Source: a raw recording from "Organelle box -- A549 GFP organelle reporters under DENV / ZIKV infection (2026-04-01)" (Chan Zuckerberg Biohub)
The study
Live A549 human lung adenocarcinoma cells, each well carrying one GFP-tagged organelle marker (SEC61B, TOMM20, EEA1 or CLTA), were imaged in 3D every 6 h on a spinning-disk confocal, in uninfected, dengue-infected and Zika-infected wells. The collection allows organelles to be compared across these conditions.

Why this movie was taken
It is one of 18 dengue fields with this marker (wells D3, D4); this one is from well D4. It was not chosen for what it shows and may be uneventful. Left: GFP-tagged CLTA, a marker for clathrin-coated vesicles, as the archive's maximum projection, which may not span the cells' whole depth; size reduced, gamma 0.7, fixed contrast, brightest parts may saturate. Right: label-free phase of the same field, one plane, reconstructed from brightfield. Scale 0.352 µm per pixel. Only four frames, at 0, 6, 12 and 18 h after the first; filming began a few hours after virus was added, exact delay and dose not given. No channel reports which cells are infected. Cells can move, divide or detach unseen between frames. Bleaching, drift and focus are not corrected. The machine-predicted nucleus and membrane channels are not shown.

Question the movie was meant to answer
Do the distribution and brightness of the CLTA signal, and the shape and number of cells, change over 18 h in a dengue-exposed well, and if so how?

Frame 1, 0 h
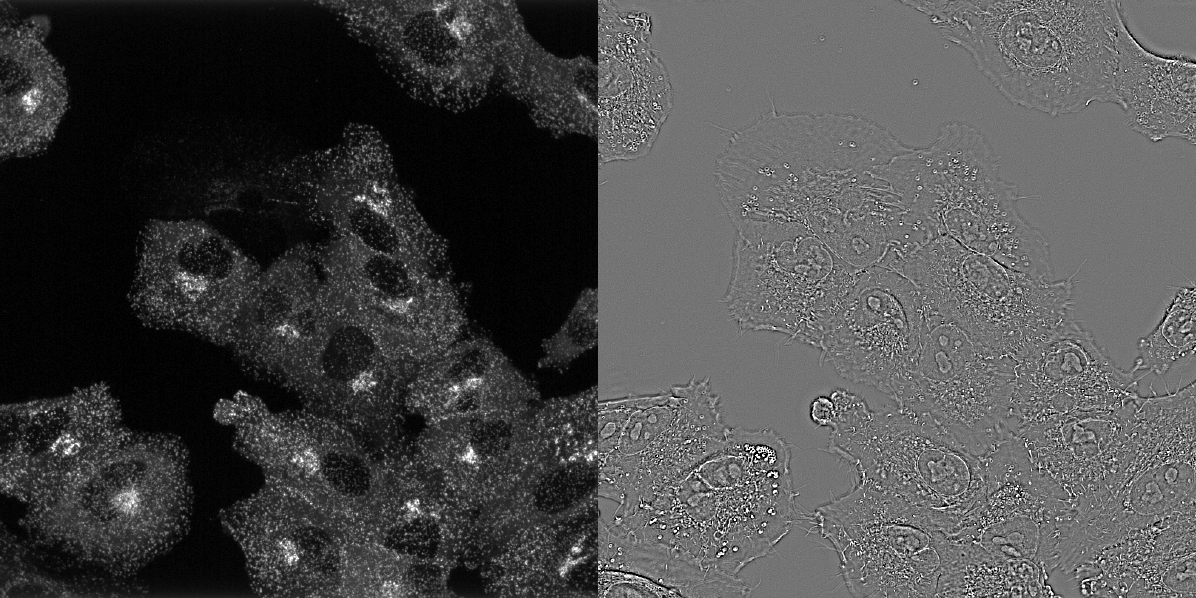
These A549 lung epithelial cells carry GFP on clathrin light chain A, part of the coat that bends membrane into vesicles. Clathrin normally works at two main sites, and both are visible: scattered puncta across each cell, probably mostly coated pits and vesicles at or near the plasma membrane plus some endosomal coats, and a bright cluster beside most nuclei, where coats on the trans-Golgi network and nearby endosomes sort cargo. Puncta also lie over the dark nuclei, as expected when pits on the cell surface are projected onto them. The diffuse haze is probably unassembled clathrin in the cytosol.

In other work, dengue virus enters many cell types by clathrin-mediated endocytosis, replicates on ER membranes and matures through the trans-Golgi. The experiment therefore asks whether infection later disturbs clathrin sorting or cell survival.

A few hours after exposure, most cells look healthy: flat, spread and in contact, with clear nucleoli and compact juxtanuclear clathrin. One spread cell at the colony's upper edge is almost unlabelled, probably a low expresser rather than a cell that lost clathrin. A cell in the lower-left group is packed with refractile vesicles or droplets, and a rounded, CLTA-positive protrusion sits at a colony edge. Neither identifies infection.

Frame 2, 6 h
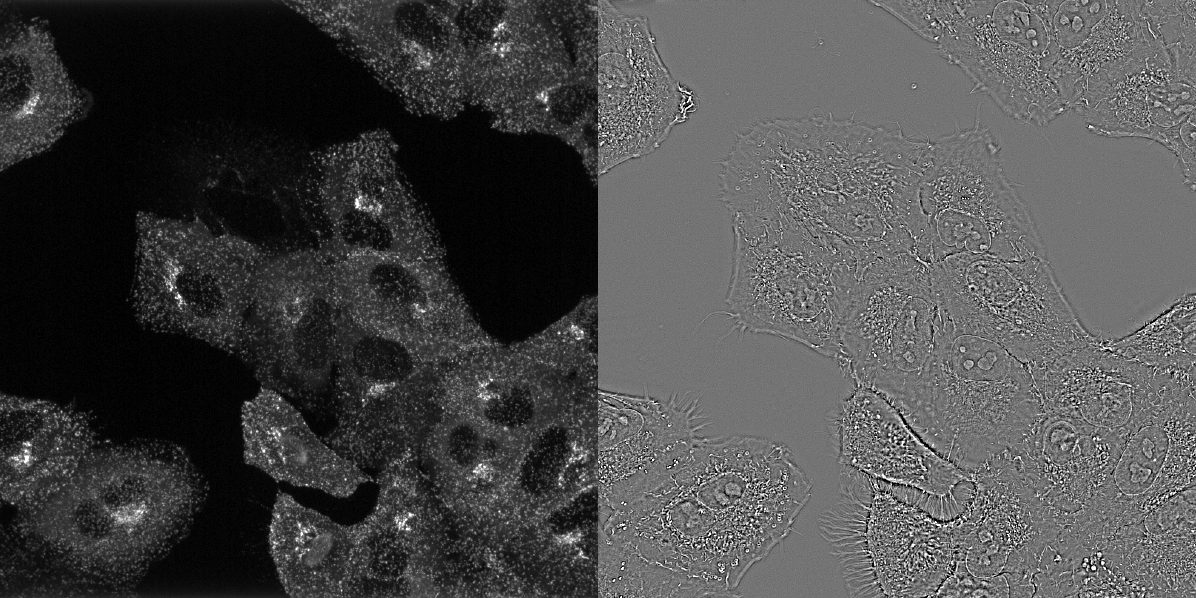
Most cells keep the two clathrin pools, surface puncta and juxtanuclear clusters, so six hours bring no field-wide loss or dispersal of coats. The cluster in one mid-colony cell looks smaller, but others nearby remain bright.

The clearest change is at the colony edge where the rounded protrusion had been. Two narrower cells now face each other across a gap, the lower one trailing dense retraction fibres. Both have loosely scattered clathrin clusters and a compact oval nucleus whose CLTA haze is at least as bright as the cytoplasm, whereas the nuclei at this edge were far darker than their cytoplasm at 0 h. This fits recent exit from mitosis: in other cells, Golgi membranes break up at mitosis before being shared out (PMC4679863), and soluble protein can be caught as nuclei re-form. The two are probably sisters, but cell number does not show it: two cells already occupied this edge at 0 h, so one would have had to leave unseen. Contraction alone remains possible.

Elsewhere cells are spreading: more nuclei occupy the upper right, through entry or division, and the cell at the right has spread to meet the colony. The packed refractile vesicles in the lower-left cell have become inconspicuous, suggesting a reversible state. None of this identifies infection.

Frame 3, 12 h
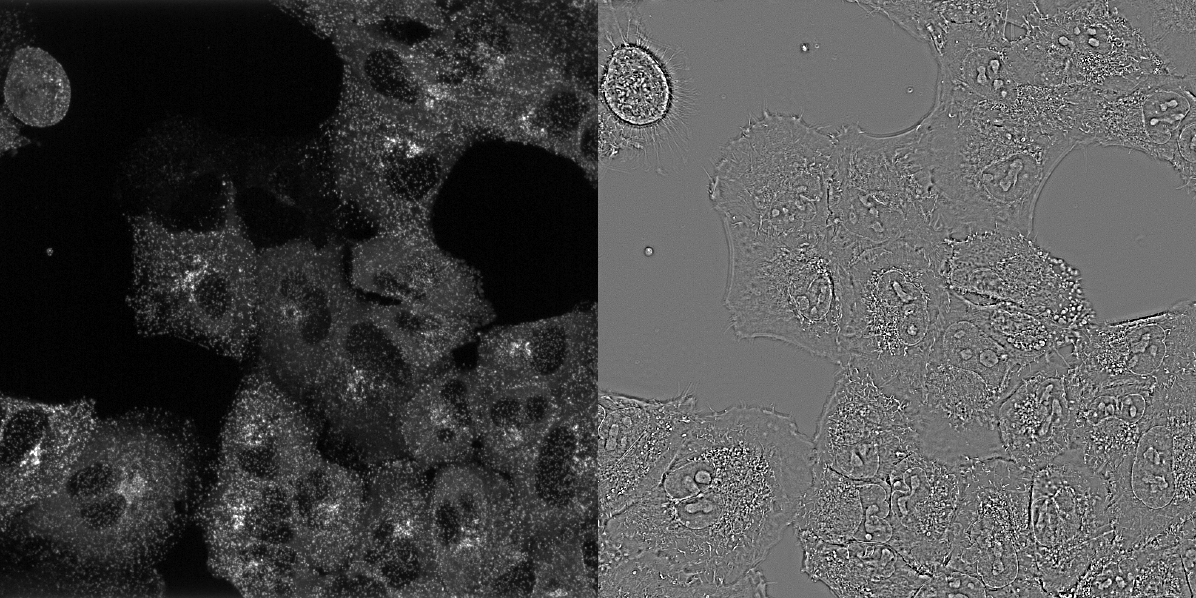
The cells are mainly moving, spreading and closing gaps, with a few probably dividing, and the field's brightest juxtanuclear clusters average about a fifth dimmer than at 6 h. The gap between the presumed daughters has closed, and cells there have dark nuclei and regrouped clusters, which favours mitotic exit over lasting retraction. Four cells now crowd this edge where two stood, so others have entered or divided unseen and the lineage cannot be followed.

Two cells separated by a cleft, with dispersed clathrin, replace one mid-colony cell, probably by division. Refractile droplets pack their outer margin, as in the lower-left cell at 0 h. Two very dim cells occupy the place of the nearly unlabelled one, as expected if low expression is inherited. A cell with a bright cluster, apparently one from the colony's upper edge, has moved roughly 20 µm and now bridges to the upper-right group.

The cell at the far upper left has rounded up on radiating retraction fibres. It has lost its juxtanuclear cluster, and clathrin haze fills it with no dark nucleus, as expected once the envelope breaks down. Mitosis fits best, but a thick cell could mask its nucleus, and early death or detachment is possible.

The leftmost colony cell's cluster is also looser, though not dimmer. Cell-cycle state, migration or infection could cause this unevenness; the frames cannot distinguish them, and no widespread cell loss is visible.

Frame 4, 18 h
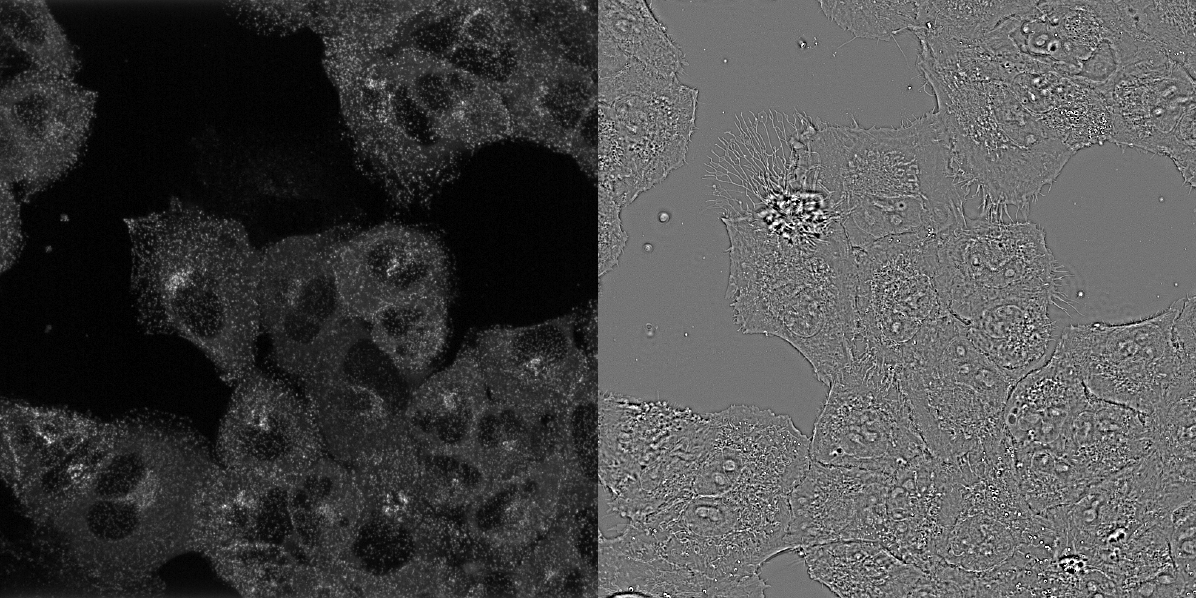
The colony largely holds its area, but one cell has now apparently collapsed and is probably dying. One of the two very dim cells at the colony's upper edge has shrunk to a dense, granular clump on long retraction fibres, while its dim neighbour stays flat. Such shrinkage is too irregular for ordinary mitotic rounding and fits apoptosis, although CLTA is too weak there to show its coats. Refractile clumps at the lower right may be debris or granular cells.

Flat cells now occupy the far upper-left site, which fits division of the rounded cell, but flat neighbours already bordered it at 12 h. The mid-colony pair has closed its cleft, lost its marginal droplets and rounded its nuclei. One of the two has a compact clathrin cluster again; its partner's clathrin is still scattered. The cell bridging to the upper-right group has partly pulled back, leaving thin strands. The leftmost cell's cluster is compact again, so its loosening was reversible.

Juxtanuclear clusters dim across the field, averaging over a third below 12 h, and surface puncta fade less. The cytosolic haze barely falls, so bleaching alone fits poorly; coats may have disassembled, but nucleoli and borders also look softer, so focus or projection depth probably contributes. Puncta persist and losses are few; nothing ties the death or the dimming to dengue.

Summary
Clathrin coats shape membrane into vesicles at two main sites. In these A549 cells, CLTA marks surface puncta and juxtanuclear clusters, probably trans-Golgi and endosomal coats, above a cytosolic haze. Both pools persist for 18 h, but the clusters dim steadily. The colony spreads until 12 h, from about 60 to 69% of the field, then largely holds its area.

At 0 h most clusters are compact. By 6 h, two cells at the colony edge have scattered clathrin and compact nuclei filled with haze; by 12 h, cells there have dark nuclei and regrouped clusters, as expected after mitosis, although other cells have also appeared there. At 12 h an upper-left cell has rounded up with no visible cluster or dark nucleus, and a mid-colony pair is separated by a cleft. By 18 h flat cells occupy the first site; the pair has rejoined, one with a compact cluster and the other with scattered clathrin. These sequences suggest that juxtanuclear clathrin is dismantled and rebuilt around mitosis, although no division was caught directly. At 18 h one very dim cell has collapsed, probably dying.

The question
Partly. CLTA distribution changes in individual cells: clusters loosen or disappear around probable divisions at 6 and 12 h, then return in several places. Across the field, the brightest clusters lose about 58% of their brightness in 18 h and puncta about 28%, while the haze stays nearly constant. Bleaching alone fits that poorly; focus, projection depth or real coat loss could contribute. Clusters also dim by about 24–33% in three uninfected fields and 35–41% in two other dengue fields, so much of the fall does not need infection. The larger fall here coincides with softer phase detail at 18 h. Cell shape changes through spreading, rounding, retraction and recovery; cells appear more numerous, through probable division and entry, with one clear collapse. Rounded or granular cells occur in uninfected fields too. With infected cells unmarked and few fields compared, the movie cannot tell whether dengue caused any of this, and lack of widespread damage does not show lack of infection. Even the entry route is unsettled: DENV-2 reportedly enters A549 cells through clathrin, yet chlorpromazine, which blocks clathrin uptake, raised DENV-3 yield in them (PMC4607419).

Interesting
1. Clathrin may regroup beside the nucleus within about six hours of division, but not equally in both presumed daughters. Confidence is low to moderate, because mitosis was missed and lineages are uncertain. Imaging every few minutes with DNA and trans-Golgi markers would time coat loss and recovery. Infected cells could then be compared at matched cell-cycle stages.

2. The lower-left cell appears to hold two nuclei beside one clathrin cluster throughout, already apparent at 0 h and clear from 6 h, so earlier failed cytokinesis or fusion is likely, with a shared Golgi. Confidence is moderate, since overlapping cells could look similar. 3D nuclear and membrane imaging, with a Golgi marker, would decide. Its packed refractile vesicles at 0 h largely vanish by 6 h; the mid-colony pair shows a similar passing state at 12 h. Lipid and endolysosomal dyes could identify them.

3. The nearly unlabelled cell is apparently replaced by two dim cells, and one collapses. Heritable low expression is likely; a link to death is a guess from one cell. Sorting dim and bright cells, then measuring total clathrin, viral antigen and caspase activity with and without dengue, would test it.

